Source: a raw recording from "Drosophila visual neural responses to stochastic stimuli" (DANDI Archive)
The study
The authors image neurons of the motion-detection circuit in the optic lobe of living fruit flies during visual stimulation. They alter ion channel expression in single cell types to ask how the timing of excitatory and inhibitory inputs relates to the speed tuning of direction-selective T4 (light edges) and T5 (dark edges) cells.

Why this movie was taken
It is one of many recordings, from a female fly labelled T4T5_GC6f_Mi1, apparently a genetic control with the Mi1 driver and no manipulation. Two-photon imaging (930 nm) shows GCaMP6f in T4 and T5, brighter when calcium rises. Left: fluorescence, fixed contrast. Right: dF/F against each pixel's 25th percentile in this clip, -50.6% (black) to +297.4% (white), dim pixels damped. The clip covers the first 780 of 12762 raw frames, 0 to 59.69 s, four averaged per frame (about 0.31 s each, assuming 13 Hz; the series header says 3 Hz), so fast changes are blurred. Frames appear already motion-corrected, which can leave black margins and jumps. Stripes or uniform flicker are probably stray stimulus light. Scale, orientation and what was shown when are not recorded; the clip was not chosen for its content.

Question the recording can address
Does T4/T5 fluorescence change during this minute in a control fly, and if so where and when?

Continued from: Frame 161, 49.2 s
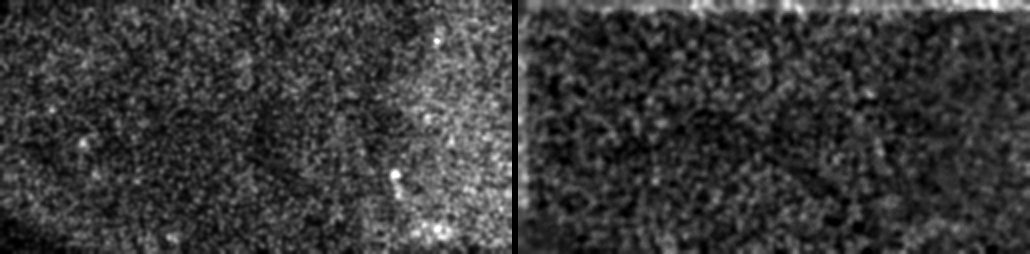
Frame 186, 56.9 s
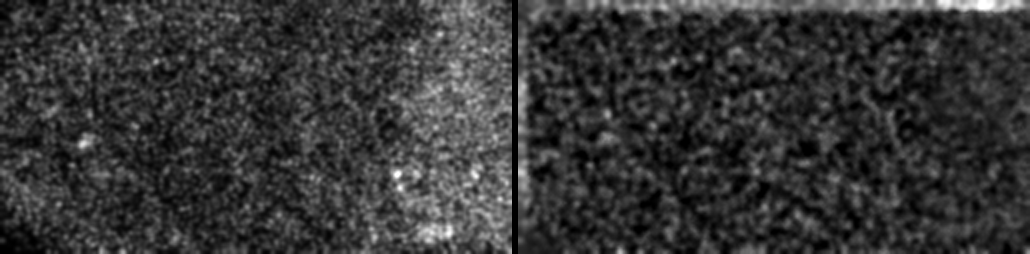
The dim T4/T5 tissue stays near baseline through 56.9 s, with no active group that builds or travels in any frame, while the stray stimulus light is low and steady. The screen was probably dark and still, so the circuit is silent in steady darkness as it was in steady light.

The site at the lower margin within the dense labelling is the exception. It stays raised after the travelling event and brightens again at 50.5 to 51.1 s, to about 60% above its quiet level. Its neighbour on the edge of the labelling rises weakly with it, and both are near rest by 52.6 s, although the inner structure remains visible. A second rise shared by the two sites fits repeated calcium activity, as between 6 and 10 s, and both came without a large change of stimulus light. Spontaneous input, or a stimulus elsewhere that the glow does not reveal, could cause it, and refocusing is not excluded.

A faint, patchy dF/F rise at 51.7 s in the upper part of the dim tissue barely exceeds the mottling and is not a convincing response. A thin curved process in the middle of the dim tissue at 54.5 s, and another beside the dense labelling at 56.9 s, each stand out in one frame. They could be neurites gaining calcium, but refocusing or noise is as likely. The fall in dF/F at 49.2 s does not persist, so it gives no support for inhibition.

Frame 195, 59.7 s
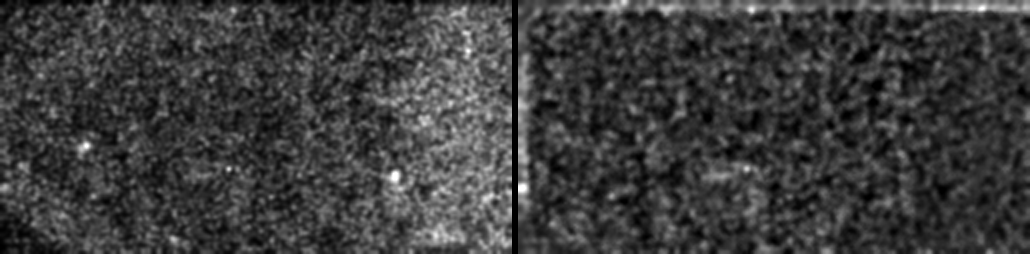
The T4/T5 population is mostly near baseline over these last three seconds, but two local changes accompany a third brightening of the screen, shown by rising stray stimulus light. The lower-margin site within the dense labelling rises to about 40% above its quiet level at 57.5 s and is back by 58.2 s. This may be a brief calcium response to a new light edge, though its neighbour on the edge of the labelling hardly joins in, so focus remains possible. In the final frame a short, elongated process in the middle of the dim tissue, with a sharp point at its end and a faint broader patch beside it, brightens in fluorescence and dF/F. That could be the start of another response, but the brain also shifts and the clip ends before it can persist or fade. A thin arched process at 58.5 s also stands out in only one frame.

Over the minute, the dim tissue gave travelling responses near 12, 23, 34 and 47 s, each while the stimulus light was rising or falling, between long silences under steady light or darkness. The order reversed between the second and third. One small part of the dense labelling joined the events near 23 and 47 s. This is what retinotopic motion detectors should do as edges sweep past, but which direction each edge moved, and any speed tuning, requires the stimulus record.

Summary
T4 and T5 neurons detect moving light and dark edges, respectively. In other work, their dendrites compare inputs from neighbouring points in space, and their axons reach four direction-specific lobula plate layers (PMC5582866). Mi1 is a main input to T4 (PMC5435463). Here GCaMP6f reports calcium, but the two types and the layers cannot be separated.

The stimulus leaves a trace in the images. A weak glow, equal over most of the tissue and present in the tissue-free corner, rises at about 8–13 s, falls at 20.5–26.5 s, rises at 32–37 s, falls at 44.5–49.5 s and rises again from about 57 s. Other flies of the dataset show the same time course, so it is stray light from the screen. Calcium travelled through the dim tissue during each of the first four changes. At 11.4–12.9 and 22.8–24.3 s it moved away from the lower margin; at 33.8–34.2 and 46.2–47.1 s it moved toward it. Two lower-margin sites, one inside the dense labelling, responded first near 23 s and last near 48 s. Between these events, under steady light or darkness, the dim tissue was mostly quiet. Stationary activity at 4.9–10.2, 23.4–32.6 and 50.5–51.4 s does not follow the light, and for the oblique strip focus is a serious alternative.

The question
Yes: T4/T5 fluorescence changes, locally and briefly, mainly in the dim tissue. The travelling responses roughly double local fluorescence, move much further than the tissue shifts, and occur when the screen changes. About 91% of the strong activity in the central dim tissue falls within light changes that fill 42% of the clip. Most of the dense labelling shows no clear response, but its lower-margin site rises by 40–60% near 23 and 48 s. The glow alone adds about a quarter to the dim tissue's signal and is not calcium. Noise, refocusing and four-frame averaging limit detection of weak or fast responses. The glow gives the timing of brightening and darkening but not the edge's direction on the screen, so direction and speed tuning remain untested. Without a manipulated fly, the movie cannot show what a manipulation would change.

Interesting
1. Activity travels one way for a brightening and the next darkening, then the other way for the following pair. The reversal between the two pairs also appears in two other Mi1 control flies, though brain motion blurs one. Light and dark edges moving first in one direction and then in the opposite one would explain this; another laboratory starts T4/T5 recordings with such edges to identify cells (PMC13211874). Confidence is high in the reversal, moderate in the cause. Align the events with the stimulus record and test whether different cells respond to each direction.

2. Most of the brightest tissue responds least, except at its lower margin. It could hold a different compartment, cells viewing another part of space, or signals diluted by high resting fluorescence. Confidence in the difference is moderate. Map it anatomically, compare absolute fluorescence changes, and present all directions and both contrasts.

3. Some groups stay active when the light is steady: the lower-margin sites at 6–10 and 50–52 s, and the oblique strip after 23.4 s. The two margin sites fluctuate together and the compact spots do not, which argues for shared calcium; the strip may only be coming into focus, because distant compact spots slowly brighten and dim in opposition. Confidence is low to moderate. Use a calcium-insensitive red marker and volumetric imaging, and compare with recordings in darkness.

